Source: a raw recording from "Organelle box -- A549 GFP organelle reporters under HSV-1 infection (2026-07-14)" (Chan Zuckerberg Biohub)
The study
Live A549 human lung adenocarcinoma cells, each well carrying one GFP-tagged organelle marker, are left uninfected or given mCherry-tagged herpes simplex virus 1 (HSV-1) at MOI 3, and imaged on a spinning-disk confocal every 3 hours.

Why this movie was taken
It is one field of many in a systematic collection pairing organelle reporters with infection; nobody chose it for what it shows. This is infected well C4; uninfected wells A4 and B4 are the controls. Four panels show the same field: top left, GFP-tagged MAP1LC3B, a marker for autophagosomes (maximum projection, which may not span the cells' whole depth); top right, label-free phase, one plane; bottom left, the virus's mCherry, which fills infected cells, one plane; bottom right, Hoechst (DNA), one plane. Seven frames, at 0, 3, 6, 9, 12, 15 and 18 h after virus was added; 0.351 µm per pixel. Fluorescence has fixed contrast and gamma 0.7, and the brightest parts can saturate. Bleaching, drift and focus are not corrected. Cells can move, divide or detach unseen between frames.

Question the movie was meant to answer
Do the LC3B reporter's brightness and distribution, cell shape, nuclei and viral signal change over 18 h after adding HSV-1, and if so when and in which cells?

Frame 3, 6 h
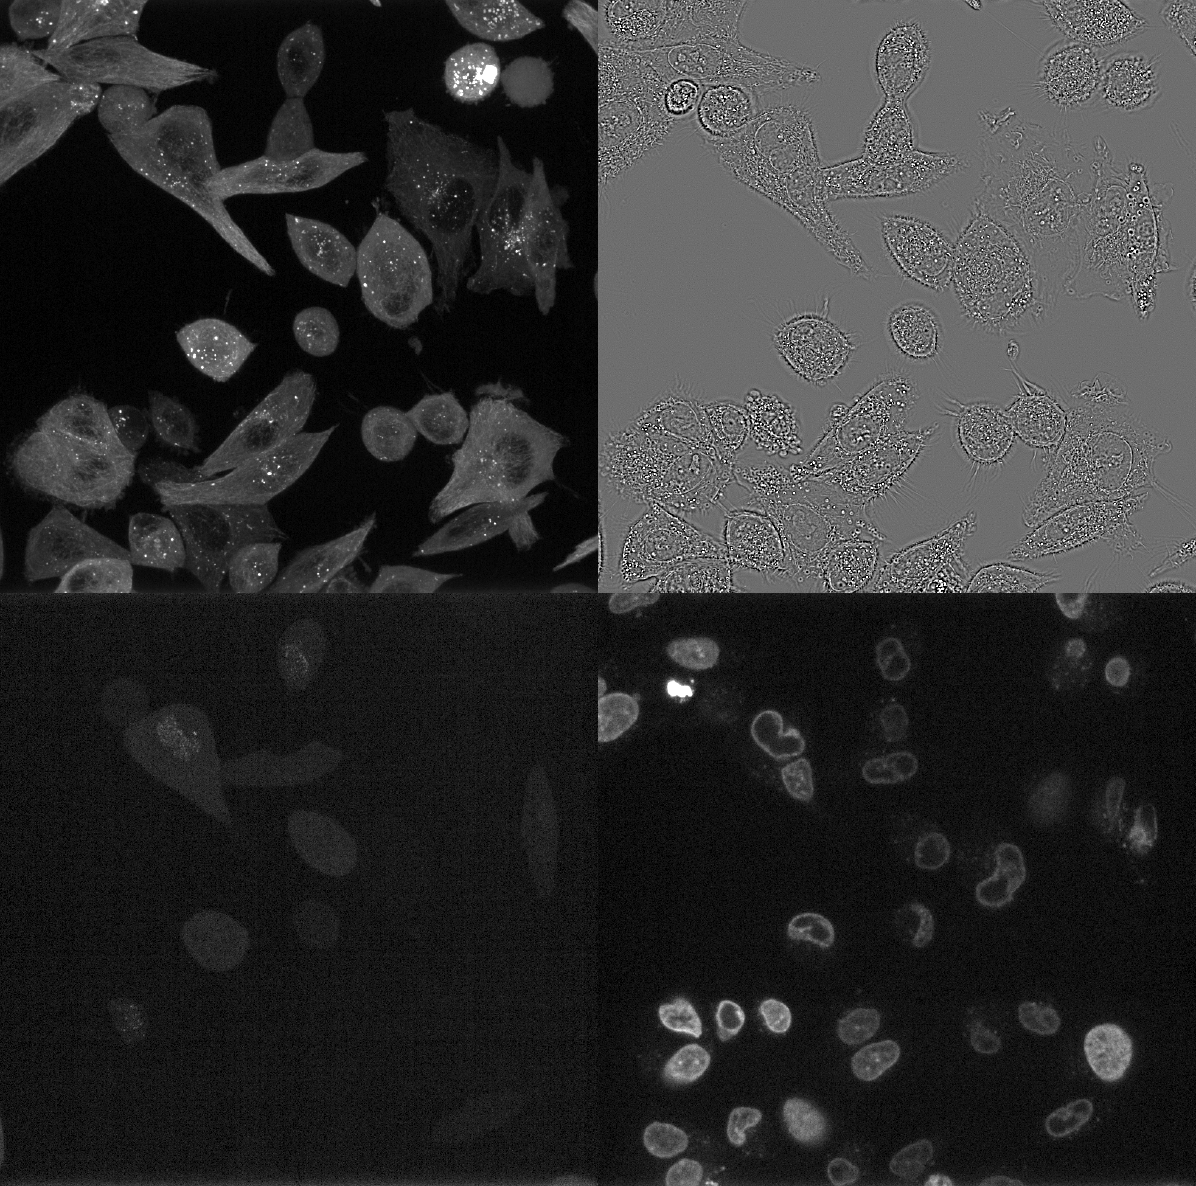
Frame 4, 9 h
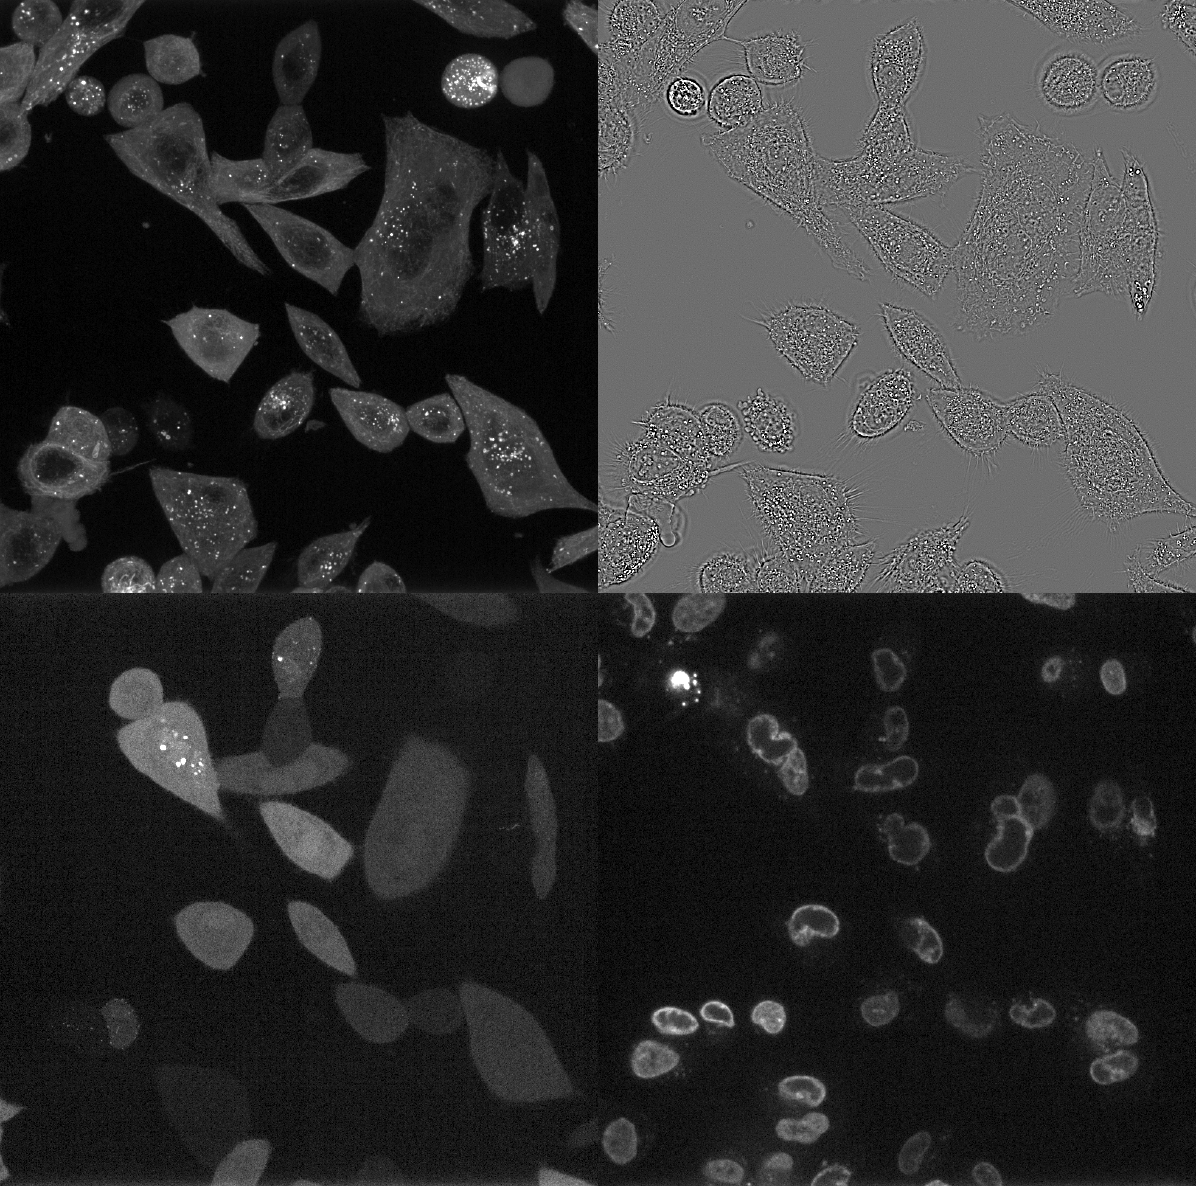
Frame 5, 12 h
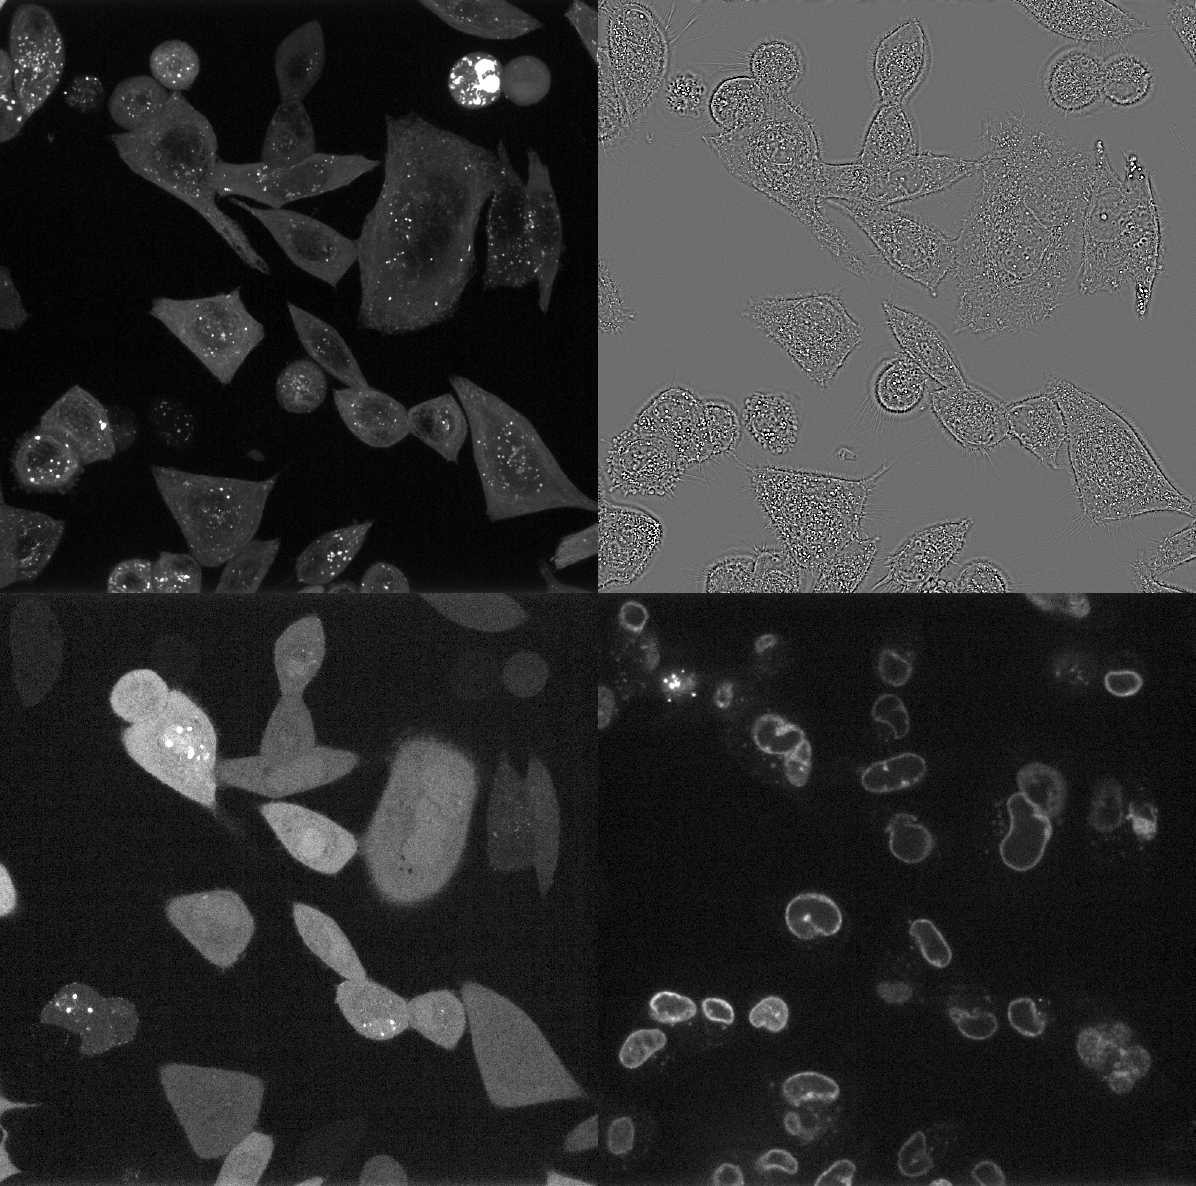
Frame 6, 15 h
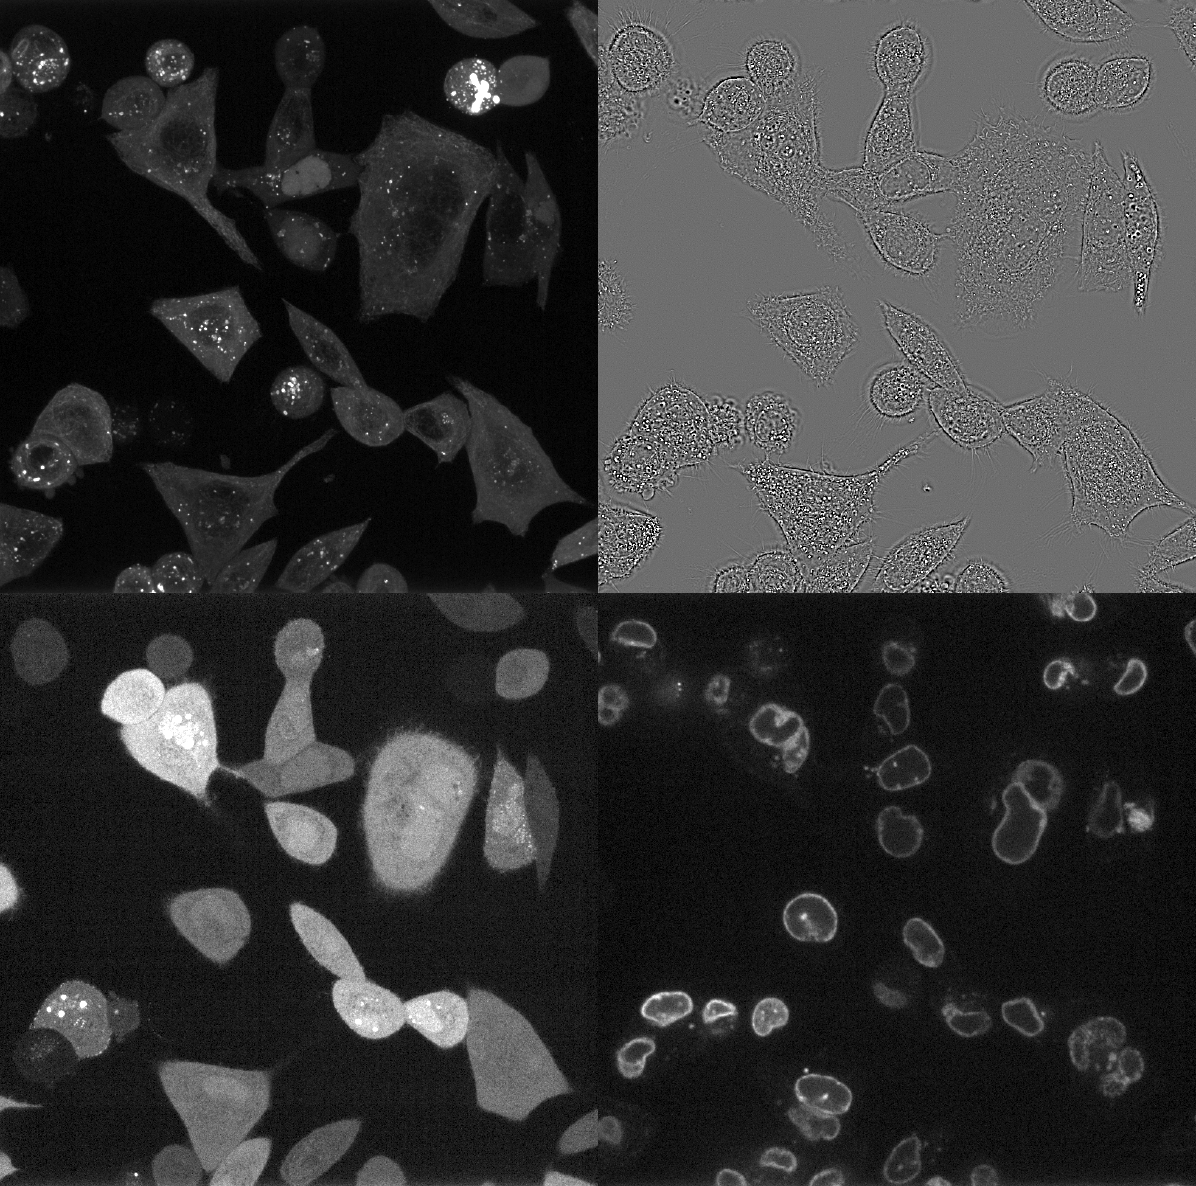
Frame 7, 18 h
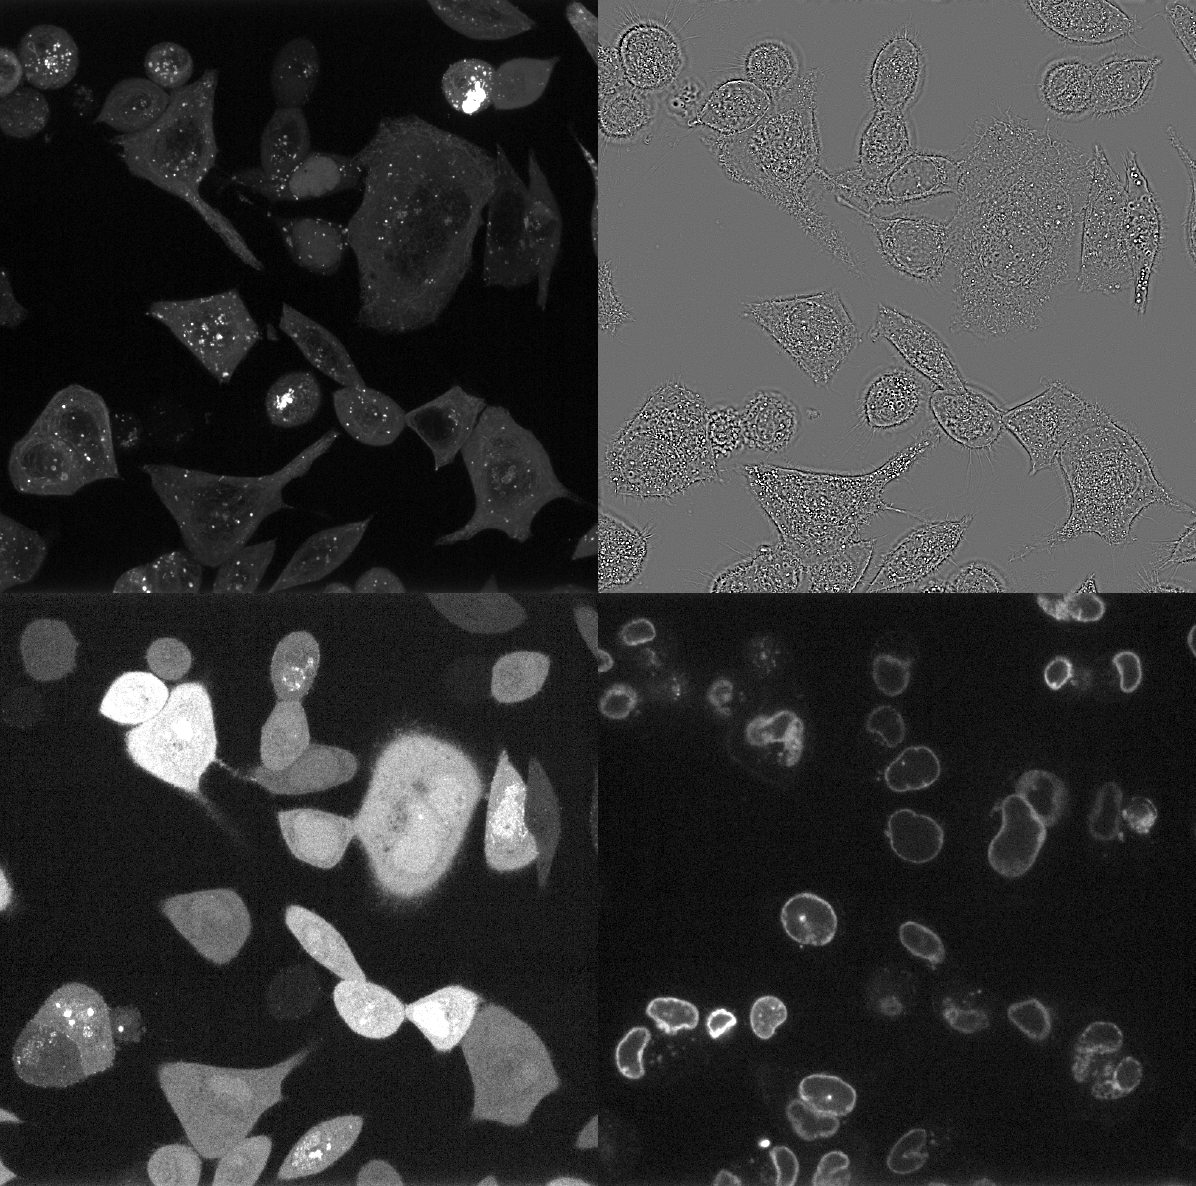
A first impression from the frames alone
LC3B reporter reverses from nucleus-dim to nucleus-bright while mCherry does not. Seen: at 12 h the reporter is dimmer over the nucleus than in the cytoplasm. By 15 h it is about four times brighter there, nuclear signal itself having more than doubled as cytoplasmic signal and puncta fall, and the state persists at 18 h. mCherry in this cell shows no matching nuclear rise, which argues against thickness alone. Inference: LC3B-I is imported or retained in the nucleus late in infection, removing substrate for autophagosomes, or cytoplasmic LC3B is preferentially lost. A few uninfected cells also have nuclear-bright reporter, so it is not infection-specific.

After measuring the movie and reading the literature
Autophagy marker drains from cytoplasm, nucleus stays bright
In 3 of 40 scored herpes-infected lung cell nuclei at 18 h, the diffuse autophagy marker LC3B drained from the cytoplasm within one 3-hour step, leaving the nucleus about three to four times brighter than the cytoplasm, while the virus's red protein stayed spread through the cell; why is not known.

Not tested, first: no GFP-only or G120A reporter, no optical sections, no membrane dye, and no second infected well at 18 h. Cause and mechanism are therefore open.

What is seen is a reversal of the LC3B reporter in 3 of 40 scored mCherry-positive nuclei at 18 h, in two fields of one well. The horizontal cell goes from a nucleus/cytoplasm ratio of 0.65 at 12 h to 3.54 at 15 h and 3.37 at 18 h. The cell below goes 0.64, 2.90, 3.49. A cell in C4_5 goes from 0.60 at 15 h to 4.22 at 18 h. A fourth, weaker case reaches 1.42. Exact ratios depend on the mask (1.8-2.1 for the lower cell at 18 h).

The GFP image is a maximum projection, which could inflate these ratios, and mCherry is one plane, so it is an imperfect control. Yet in the horizontal cell GFP has holes at Hoechst-bright chromatin, and in all three the Hoechst-GFP correlation in the nucleus turns from positive to -0.60 to -0.74. Retraction alone does not do it: only 1 of 15 linked steps with over 15% area loss switched. mCherry stays in the cytoplasm at N/C 1.10-1.34.

The first reader's emphasis on import is too strong. Only the horizontal cell's nucleus exceeds all its earlier values; in the lower cell summed nuclear GFP is flat, and in the third the nucleus only returns to its 12 h level. Total GFP falls 30-45%. Loss from the cytoplasm with nuclear retention fits better. Puncta do not clearly fall in the switching step in the first two cells, so starvation of autophagosome formation is untested.

D4 shows none (0 of 45), but presumably ends at 15 h. Two uninfected movies show no reversal; their few nuclear-bright cells are stable at 1.2-2.0. HSV specificity is not established.

No paper accompanies the record. PMC12294389 found no nuclear GFP-LC3 in HSV-1 cells at 6 h; nuclear EGFP-LC3 without infection (PMC2843706) and LC3 retention by Rift Valley fever virus (PMC10986958) are known. What remains new is the late, abrupt timing in live HSV-1 cells. Deciding tests: the archive's 3D GFP stacks, GFP-only and G120A reporters, a membrane dye, and faster imaging from 12 h.

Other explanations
1. Projection or thickness artefact. GFP is a maximum projection, mCherry one plane, so mCherry is an imperfect control. It could inflate the ratio and the apparent nuclear rise. It does not easily make chromatin-shaped holes or the sign flip; 14 of 15 shrinking linked steps did not switch, and compact uninfected cells (n 32 cell-frames) reach at most 1.57. As full cause 0.07; as contributor to size 0.4.

2. Free GFP cleaved from LC3. Against: mCherry N/C 1.10-1.34 and published EGFP even. No GFP-only control. 0.15.

3. Plasma-membrane leakage or dying. Against: cytoplasmic mCherry does not fall (H 209 to 238, L 397 to 431). This holds only if mCherry is small and soluble; the record does not name the fusion. 0.1 for leakage; a pre-death state without leakage is open, 0.4.

4. Nuclear-pore impairment (PMC6584977). Simple mixing gives about 1, so binding would be needed too. 0.15 as contributor.

5. Pre-existing nuclear-bright variants, as in uninfected wells. These are already bright and stable; the three cells start at 0.60-0.65 one frame before. 0.03.

6. Mistaken identity or overlap. 0.02; Hoechst and mCherry shapes are continuous.

7. Not HSV-specific. Not excluded: only two uninfected fields were scored and no uninfected retracting cells were tracked.

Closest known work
Nearest opened: PMC12294389 (passages). Same: GFP-LC3 in HSV-1-infected nuclei. Opposite result: none in the nucleus at 6 hpi, MOI 40, fixed HOG cells; nuclear antibody staining judged non-specific; LC3B absent from the nuclear fraction and lower in cytosol. Left as new: a time-resolved reversal at 15-18 h in live A549 cells, in 3 of 40.
- PMC2843706 (passages): steady nuclear enrichment of EGFP-LC3 about 1.8-fold, uninfected, in slow complexes; no switch.
- PMC10986958 (passages): Rift Valley fever virus NSs retains LC3 in the nucleus; same kind, different virus, fixed cells.
- PMC13622259 (passages): stretch drives nuclear LC3; different cells and stimulus.
- PMC6584977 (passages): HSV-1 nuclear-pore impairment; no LC3.

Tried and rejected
- First automatic scan (GFP-only mask) gave false positives from background or neighbours; replaced by mCherry-limited rings.
- Rejected on sight: main (165,62), C4_5 (238,262) and D4_4 (219,455) are rounded cells with puncta over the nucleus; D4_4 (140,499) is an overlapping pair. D4_4 (542,111) scored 3.46 by watershed but is a rounded cell without a nuclear-bright area.
- C4_5 (486,63) scored 2.72-3.30 by watershed, 1.42 by local ring; kept only as weak.
- Retraction as sufficient cause: 1 switch in 15 shrinking steps.
- Uninfected values above 1.5: 12 of 13 hits recur at the positions of large or paired nuclear-bright cells; one, other7 frame 4 (194,446), is a mask error in a dark-nucleus cell.
- Field-overlap test was uninformative: best shifts overlapped only slightly.
- Not opened: A4_3, A4_7, B4_5, B4_7 (limit of 5).

